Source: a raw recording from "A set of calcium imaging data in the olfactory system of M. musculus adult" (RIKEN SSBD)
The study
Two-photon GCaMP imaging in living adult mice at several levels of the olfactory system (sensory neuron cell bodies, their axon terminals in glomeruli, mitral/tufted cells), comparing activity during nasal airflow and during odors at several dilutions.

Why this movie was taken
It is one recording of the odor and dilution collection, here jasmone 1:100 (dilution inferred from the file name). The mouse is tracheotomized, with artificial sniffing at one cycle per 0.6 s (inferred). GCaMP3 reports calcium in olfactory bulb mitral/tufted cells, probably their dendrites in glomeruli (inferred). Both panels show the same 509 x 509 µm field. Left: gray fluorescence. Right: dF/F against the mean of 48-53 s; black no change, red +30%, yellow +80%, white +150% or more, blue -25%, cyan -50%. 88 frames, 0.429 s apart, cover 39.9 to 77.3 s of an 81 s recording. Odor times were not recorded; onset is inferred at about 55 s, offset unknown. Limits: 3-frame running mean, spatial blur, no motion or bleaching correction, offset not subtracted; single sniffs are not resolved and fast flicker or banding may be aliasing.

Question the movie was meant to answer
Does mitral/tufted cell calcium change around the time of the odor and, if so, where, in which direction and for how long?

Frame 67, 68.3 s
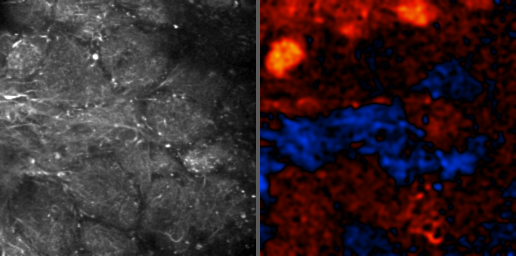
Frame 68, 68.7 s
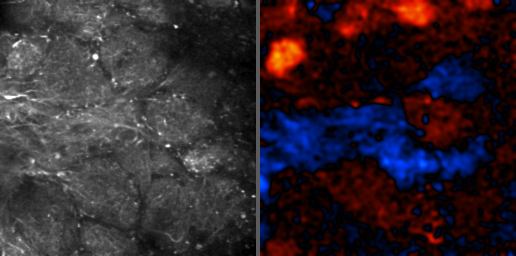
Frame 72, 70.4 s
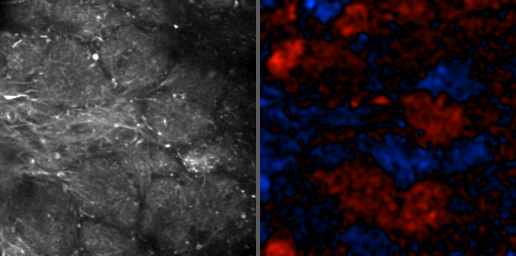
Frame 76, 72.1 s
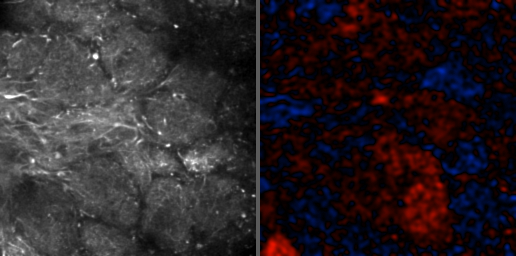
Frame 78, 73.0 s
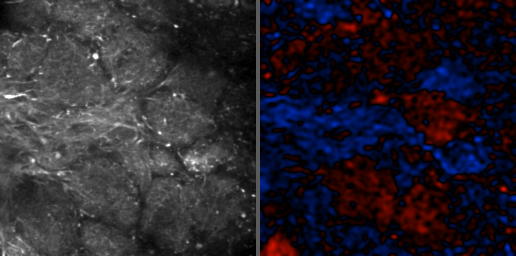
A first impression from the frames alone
Neighboring co-responders part company at odor end: one is suppressed, the other is not. Seen: the connecting territory and strongest responder rise and fall together during odor, but at 68.7-70.0 s the former is 10-13% below reference with a sharp border while the latter sits near or above it. By 71.7-75.2 s the connecting territory is above reference too. The weaker of the two shows the undershoot. Inference: this argues against afterhyperpolarization simply scaled to excitation and favors different inhibitory circuits, different loss of airflow drive, or residual calcium hiding an undershoot.

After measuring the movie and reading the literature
Neighboring responders diverge briefly after odor ends
In 3 of 3 repeats from one field of one mouse, when a 12-second odor response ends, one of two neighboring patches of olfactory-bulb output neurons drops below its resting calcium level for about 2 seconds while its more strongly driven neighbor makes only a shallow dip and stays above rest.

Limits first: this is one field, one odor and three trials, with no sensory-terminal, dilution, airflow-off or pharmacological control. The mechanism is untested.

What is seen: two adjoining patches of mitral/tufted dendrites respond together to jasmone (trace correlation 0.95-0.97) and diverge when the response ends near 68 s. In 3 of 3 trials the connecting territory lies 18-23% below its pre-odor level at 68.7-70.0 s while the strongest responder lies about 10% above; by 71.7-75.2 s both are above. Of eight excited regions the same four undershoot in every trial, and the tile map repeats (r 0.93-0.95). The bright-spotted cluster undershoots but stays low, so it does not follow the connecting territory to the end.

Could processing make it? The running mean and blur have non-negative weights (established), so alone they cannot push a trace below its baseline; they do smear timing and widen the border. Signs survive other reference windows and black levels, but percentages do not (connecting -14 to -29%). No motion correction was made; steps occur at different times in the three trials, yet the map is the same. The excerpt ends at 77.3 s, so the end of the plateau is unseen.

What weakens the first reader's contrast: the stronger patch also dips, 7-12 points below its later plateau, beyond any pre-odor window, against 32-34 points in its neighbor. The dip is larger near the border, and the border spans about 50 um, so spill-over or intermingled dendrites contribute. It is graded suppression on a shared plateau.

Interpretation: simple scaling to excitation fails as sole cause; the largest responder dips less, and another strong glomerulus not at all. Yet in absolute fluorescence a moderate relation remains (rho -0.36 to -0.49), so a contribution is possible. Residual calcium cannot hide an equal dip by 69.5-70 s but may hide about 7 points at 68.3 s. Airflow continues afterward, though a brief reduction cannot be excluded.

I first thought undershoot follows sniff-driven baseline (tile rho -0.54 to -0.63). That does not generalize: outside one central belt it vanishes (0.03/-0.10/0.00), and across eight regions it is significant in 1 of 3 trials. Only this remains: the belt that carries the sniff rhythm also undershoots. Sensory adaptation and local inhibition stay open.

The source paper's text was not available. Nearest opened: PMC6662826, with heterogeneous post-odor excitation and suppression of mitral and tufted cells shaped by interneurons; PMC8474650 shows complex off responses in M/T glomerular output. What is left is a clean, repeatable example of a known kind.

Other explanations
1. Afterhyperpolarization or adaptation simply scaled to excitation: about 10% as sole cause. The largest responder dips least of the pair in 3 of 3 trials; bottom-left (peak +122 to +136%) has no dip. But on absolute dF the relation is stronger (rho -0.38/-0.49/-0.36), and dip relative to plateau versus peak is -0.24/-0.33/-0.28, so a contribution is not excluded, nor are differing cell properties (mitral versus tufted mix).
2. Residual calcium hiding an equal undershoot: about 5%. With the bottom-left decay, predicted residue at 69.1-70.0 s is -1 to 8% while 8-11% is observed. Against me: at 68.3 s prediction (25-31%) exceeds observation (18-24%) by about 7 points, so a small early dip may be hidden. Assumes equal decay.
3. Loss of airflow at odor end: about 5%. The 0.66 Hz sniff line persists in frames 68-76 (connecting 0.017/0.034/0.029; before 0.024-0.027). In main both members of the pair are lower (0.017, 0.008 in the strongest), and only two alias cycles fit, so a brief reduction is possible.
4. Sensory-neuron adaptation or hyperpolarization: open, about 35% as mechanism; untested.
5. Glomerulus-specific bulbar inhibition: open, about 40% as mechanism; untested.
6. Axial movement: below 5%; same map in three trials with steps at different times.
7. Lingering odor: plausible for the late plateau (sniff line raised in both neighbors, 0.028-0.045), not for the dip.

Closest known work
Nearest: PMC6662826 (passages read). Tufted and mitral cells show excited and suppressed "off" responses in the 2-4 s after odor, changed when EPL interneurons lose GABA release. Same: heterogeneous post-odor M/T suppression. Left as new: only that two adjoining, co-responding territories diverge reproducibly at offset, the weaker one dipping more; that paper's passages concern single cells.
PMC8474650 (passages read): two-photon M/T glomerular output, 62/500 measurements complex, including off responses and off increase then suppression, not seen in input. Post-excitation undershoot is not named in the passages read.
PMC8059884 (passages read): glomeruli differ in temporal pattern for one odor; M/T suppression usually accompanies reduced glutamate. Mostly the odor period.
PMC7378796 (passages read): baseline sniff-locking in M/T cells; no post-odor analysis in passages read.
PMC13116878 (passages read): inhomogeneous, partly airflow-driven basal glomerular activity proposed to permit graded decreases; not post-odor.
PMC6397952, PMC3578271, PMC3610170, PMC8127944: passages read, not this pairing. PMC5719977, PMC4219419: word search without match.

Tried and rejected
Lateral motion and focus. Simple response-size scaling. Full concealment by residual calcium. Airflow stopping for the whole post-odor period. My earlier claim that sniff-driven baseline best predicts undershoot: withdrawn as a general statement after a check. Reference window and black level. "Suppressed versus not suppressed": replaced by graded. A check failed on syntax, rerun as a check. The last search was refused, limit reached.

